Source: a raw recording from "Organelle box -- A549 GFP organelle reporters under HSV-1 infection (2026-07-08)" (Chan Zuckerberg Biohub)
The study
Live A549 human lung adenocarcinoma cells, each well carrying one GFP-tagged organelle marker, were filmed uninfected or infected with mCherry-tagged herpes simplex virus 1 (HSV-1) at MOI 3. The collection allows organelles, nuclei and cell shape to be compared with and without virus.

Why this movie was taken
It is one of 18 uninfected control fields (wells A1, D1) for the SEC61B marker, against 32 infected fields (wells B1, C1). No virus was added here. Nobody chose it for its content and it may be uneventful. Four panels show one field: top left, GFP-SEC61B (endoplasmic reticulum), a maximum projection that may not span the cells' whole depth; top right, label-free phase, one plane; bottom left, the virus's mCherry channel, which would fill infected cells, one plane; bottom right, Hoechst (DNA), one plane. Spinning-disk confocal, 0.351 µm per pixel. Seven frames, at 0, 3, 6, 9, 12, 15 and 18 h after virus was added to the infected wells; cells can move, divide or detach unseen between frames. Contrast is fixed, fluorescence is shown at gamma 0.7, and the brightest parts can saturate. Bleaching, drift and focus are not corrected.

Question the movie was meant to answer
Without virus, what happens over 18 h to the reporter's distribution and brightness, the nuclei, and cell number and shape?

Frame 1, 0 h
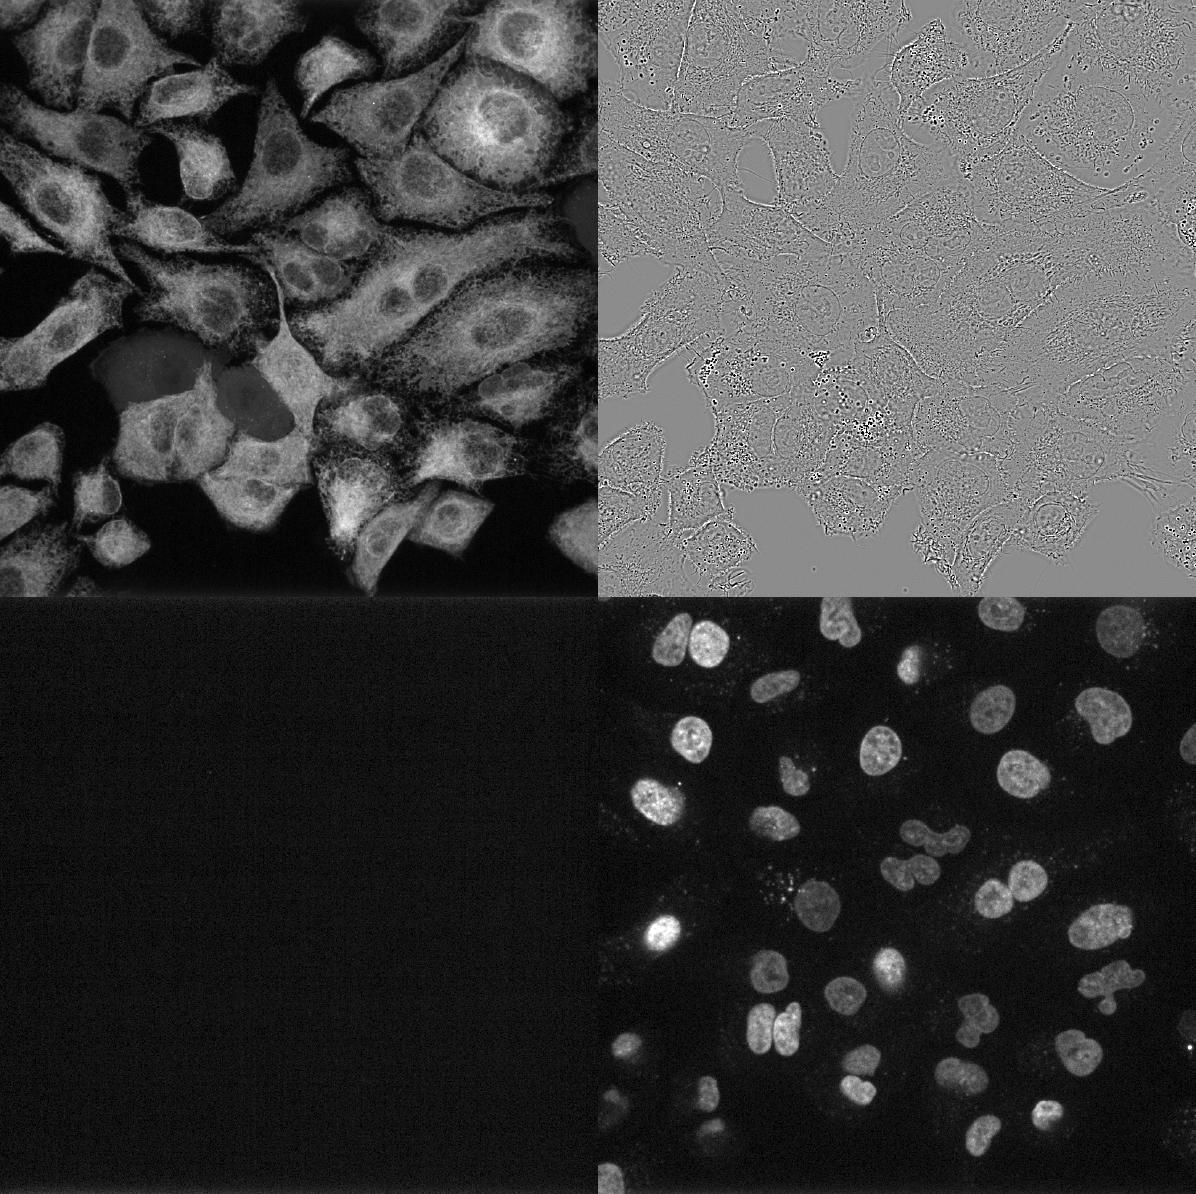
These A549 cells are an attached layer of lung epithelial tumour cells, and GFP-SEC61B marks the endoplasmic reticulum (ER) membrane. SEC61B is the small tail-anchored subunit of the Sec61 channel, which threads new secretory and membrane proteins into the ER. The ER is continuous with the outer nuclear membrane, and motors, microtubules and membrane-shaping proteins keep remodelling it. HSV-1 makes its glycoproteins there and leaves the nucleus through the nuclear envelope, so this uninfected field shows how much the ER, nuclei and cell layer change on their own.

At the start the cells are spread and attached in a patchy layer covering about three quarters of the field, with open ground between groups. Their ER is dense around the nucleus and thins to a lacy network at the edges, with a faint rim around many nuclei, while DNA-filled interiors exclude the reporter. Expression varies between cells. Two neighbours, and a third cell cut by the field's edge, carry only a dim, smooth signal without a network, so they probably lack the ER-targeted reporter; free GFP or autofluorescence could give the residual glow. Most nuclei are smooth ovals with textured chromatin, but several are lobed and some cells hold two, probably reflecting this line's unstable genome and imperfect divisions. No condensed mitotic chromosomes are obvious. The mCherry channel is empty, as expected without virus.

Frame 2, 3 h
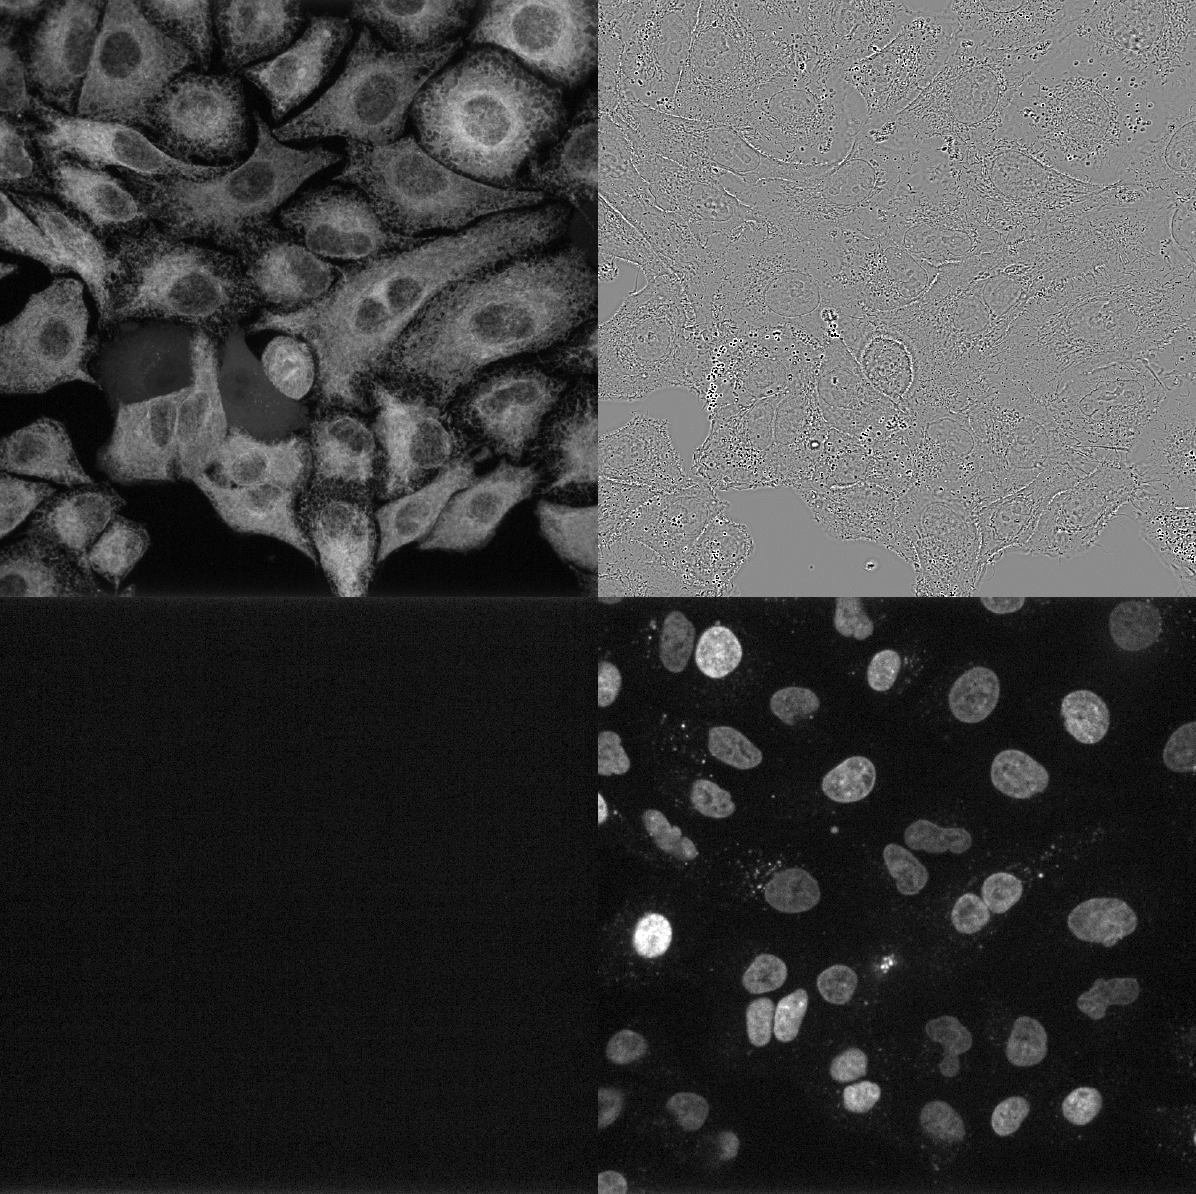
Uninfected A549 cells are migrating and respreading, and their ER follows each change in cell shape. Cells beside the upper-left gap have broadened and largely closed it, and several compact cells at the lower left have flattened. Throughout, the reporter keeps its dense perinuclear ER and lacy margins, with no clear overall brightness change.

The clearest event is in the tapered cell beside the dim pair. It has pulled in its long process and rounded up, leaving debris along the former path in phase. Its ER now fills a compact oval with brighter internal streaks. This is probably mitotic rounding, in which cortical actomyosin tension lifts the cell body. No metaphase plate confirms it: Hoechst shows only small bright spots there, perhaps because the chromosomes lie above that plane, so early death or detachment remains possible. Its dim neighbour has spread and changed shape but still shows no network, supporting absent ER targeting. The mCherry channel stays empty, so these changes need no virus.

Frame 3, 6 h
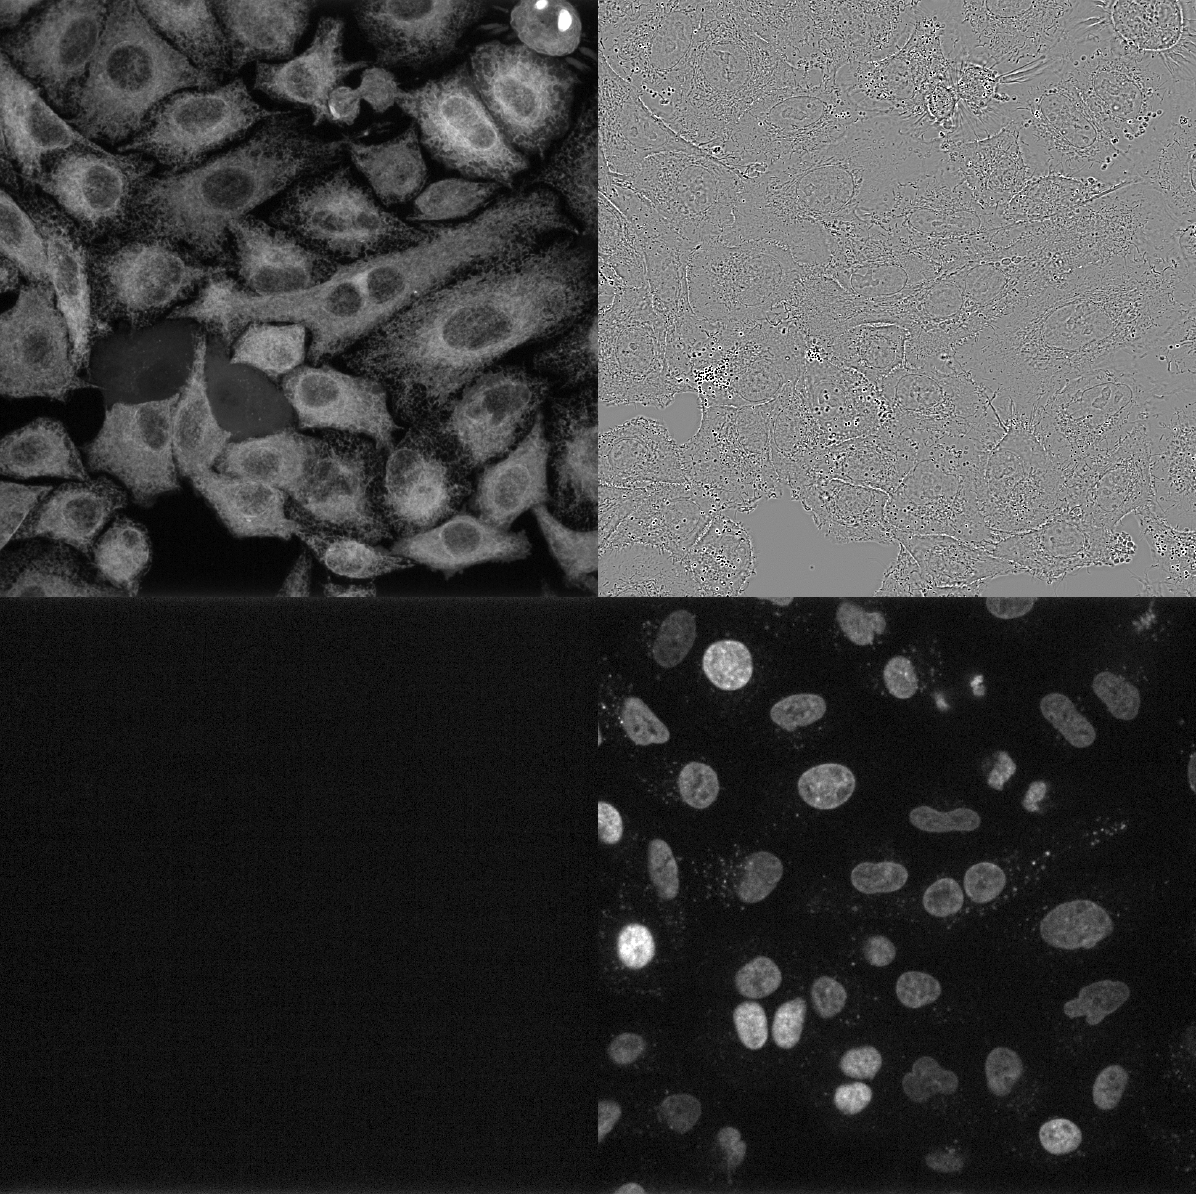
The uninfected cells are proliferating: several passed through mitosis in this interval. Where the oval cell sat beside the dim pair, two compact neighbours now lie side by side, each with an intact nucleus and a respread ER network. This supports the mitotic-rounding reading at 3 h and makes death unlikely.

Farther up, a large spread cell has apparently given way to two small ones with small, irregular nuclei, probably fresh daughters still decondensing their chromatin. The large bright cell above it also seems to have become a pair. Nearby, two small rounded bodies, each with a compact DNA mass and with fibres left on the substrate, are probably finishing cytokinesis, though fragmentation cannot be excluded. The top-right cell has rounded on retraction fibres with irregular, condensed-looking DNA, so it is probably in mitosis; the two intense SEC61B patches inside may be gathered ER.

Interphase cells keep their perinuclear ER and lacy margins, and mCherry stays empty, so rounding and ER compaction occur without virus.

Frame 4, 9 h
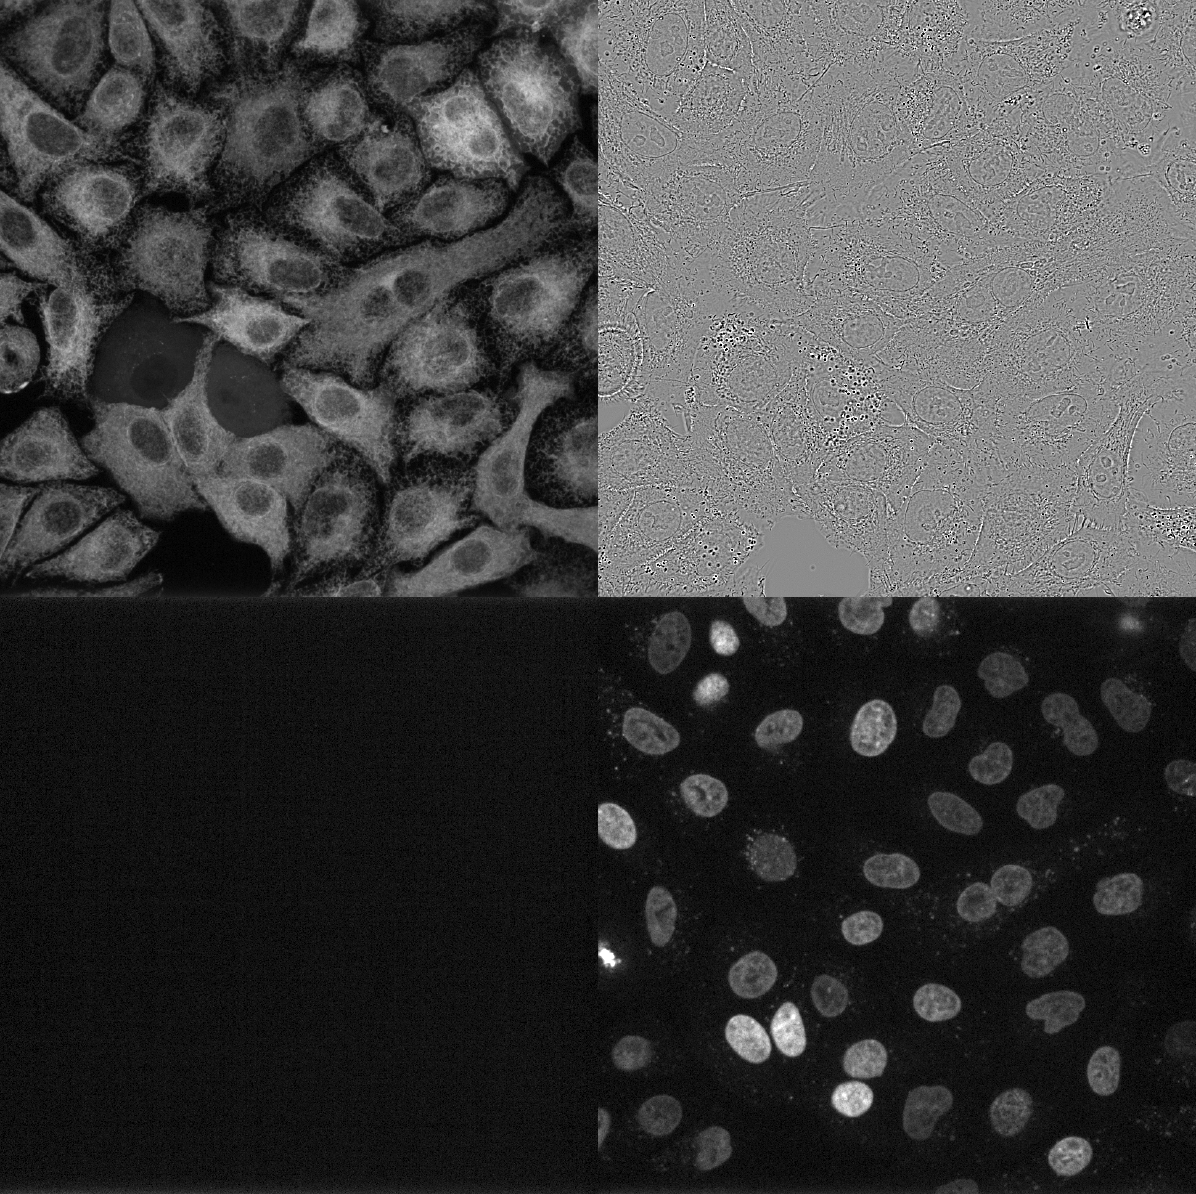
The uninfected A549 cells keep cycling, and this frame shows how divisions seen at 6 h ended. The two small rounded bodies near the upper middle have apparently become spread neighbours with smooth, indented nuclei, supporting cytokinesis over fragmentation. The pair with irregular nuclei just below has also spread, with larger nuclei, as expected when chromatin decondenses and the envelope re-forms.

The rounded top-right cell has probably divided too. Two flat cells with strong reporter and intact, dim nuclei like their parent's now occupy its place, partly cut off by the field's borders. A granular body about 11 µm across lies over their junction with blurred, out-of-focus DNA and little reporter; it is probably a dying or detached cell, or a fragment of one, whose origin is unseen.

New divisions probably occurred as well. The cell with a large, Hoechst-bright nucleus at upper left is replaced by two small cells with small bright nuclei, and the broad cell right of the binucleate one by two cells with smaller nuclei. At the left edge, a Hoechst-bright cell has rounded around intensely condensed DNA, probably in mitosis.

Respread daughters regain perinuclear, lacy ER, while mCherry stays empty.

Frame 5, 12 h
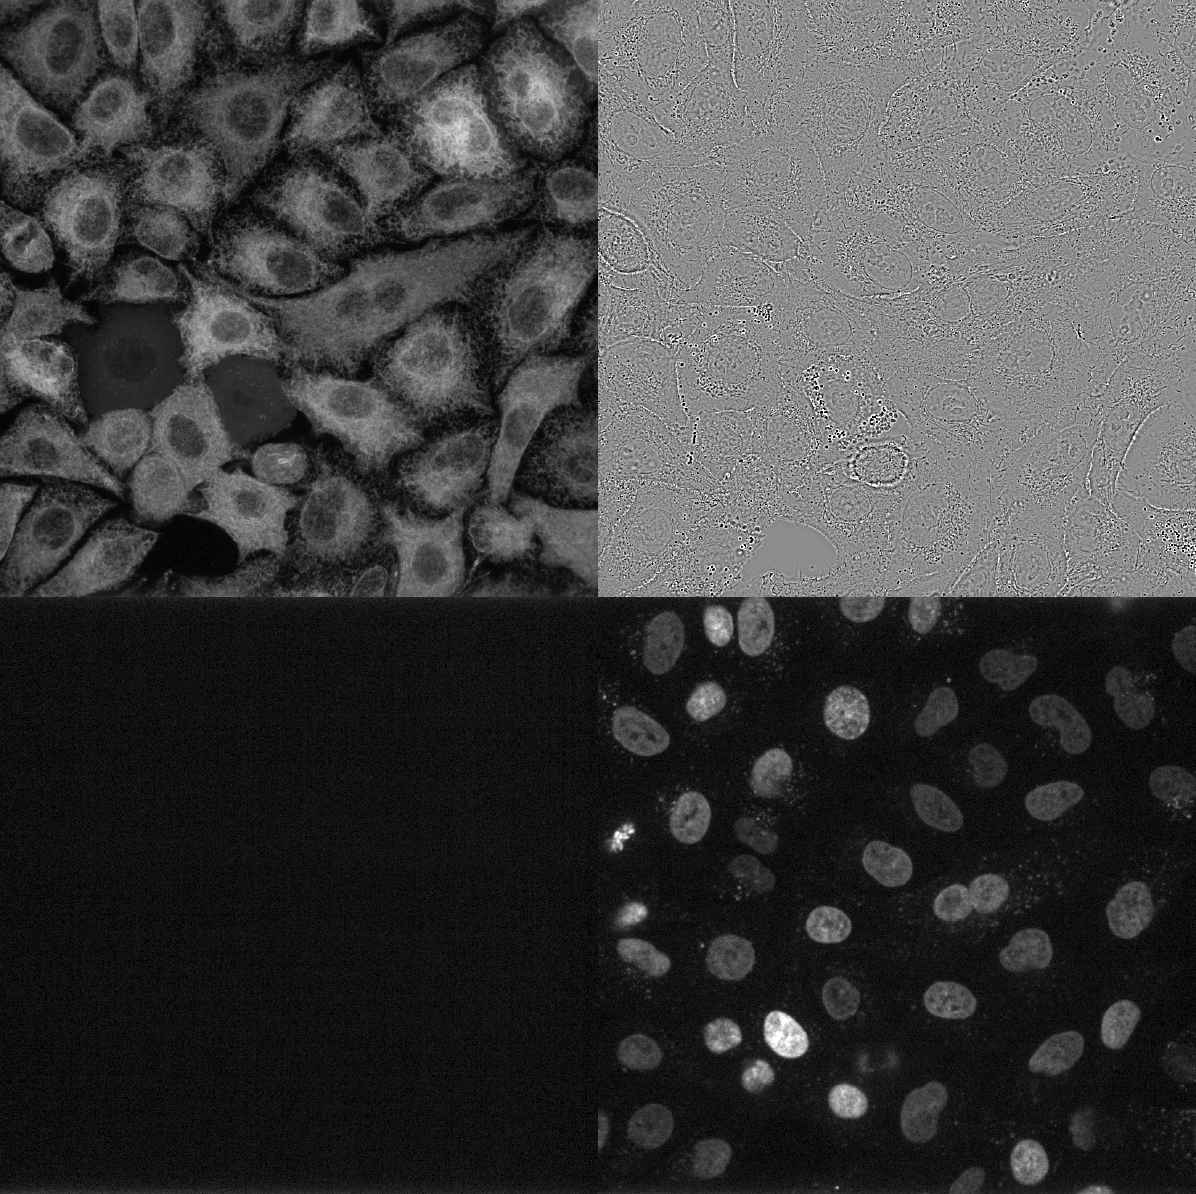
The uninfected A549 layer is still cycling, with cells now at several stages of division. Below the left dim cell, a broad cell with a Hoechst-bright nucleus has been replaced by two rounded neighbours with smaller nuclei, probably recent daughters. Above that dim cell, one broad cell has likewise given way to two small cells with small, faint nuclei.

Below the right dim cell, a spread cell has rounded and become refractile. Two blurred DNA patches about 10 µm apart suggest chromosomes above the Hoechst plane, perhaps separating, while its compacted ER holds bright streaks, probably membrane sheets excluded from the spindle. At the left edge, a bright nucleus has become an irregular condensed clump in a rounded cell, so mitosis is likely. The cell that rounded lower on that edge is gone; a small, blurred nucleus nearby may be its daughter.

At the top right, the cell at the right border keeps an intact nucleus and spread ER, as expected of a daughter back in interphase. The granular body is no longer over the junction; a blurred DNA glow at the upper border is probably the same body drifting out of the field, so its fate stays open. Interphase ER remains perinuclear and lacy, and mCherry stays empty.

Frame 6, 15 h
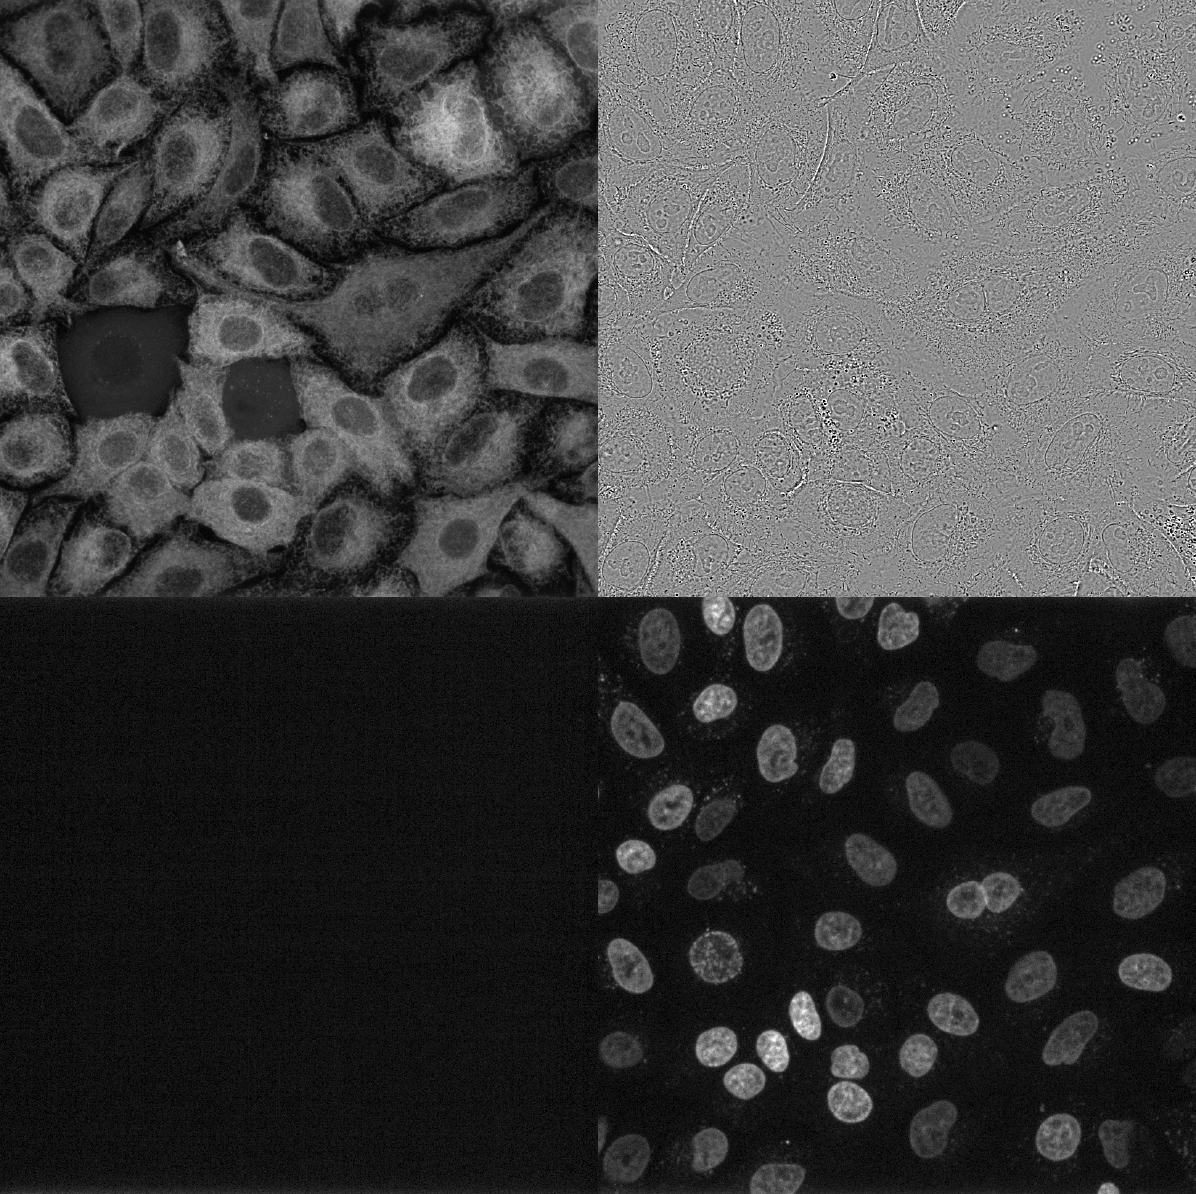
Divisions visible or suspected at 12 h have completed, and the daughters are packing into a more continuous layer. The rounded cell below the right dim cell has given way to two flattened cells with small nuclei and spread ER, so its paired DNA patches probably were separating chromosomes. Just to the left, the cell with the most Hoechst-bright nucleus has also apparently divided, leaving two smaller nuclei with about half its Hoechst signal each, as expected if it was in G2 with duplicated DNA. The two rounded neighbours beside it have flattened and regained lacy ER. At the left edge, the condensed clump is replaced by a smooth nucleus, probably a daughter; a second nucleus at the border may be its sister.

In the upper middle, the spread cell with a large bright nucleus and relatively dim ER has probably divided as well: two narrow cells with similarly dim ER and smaller nuclei now flank its former place.

Spreading and migrating cells have filled the bare patch below the central cluster, and about nine tenths of the field is covered. The left dim cell's chromatin looks more granular, possibly early prophase, though its nuclear outline persists and Hoechst puncta could mimic this.

The binucleate cell remains undivided. Interphase ER keeps its perinuclear density and lacy margins without a clear brightness change in this interval, and mCherry stays empty.

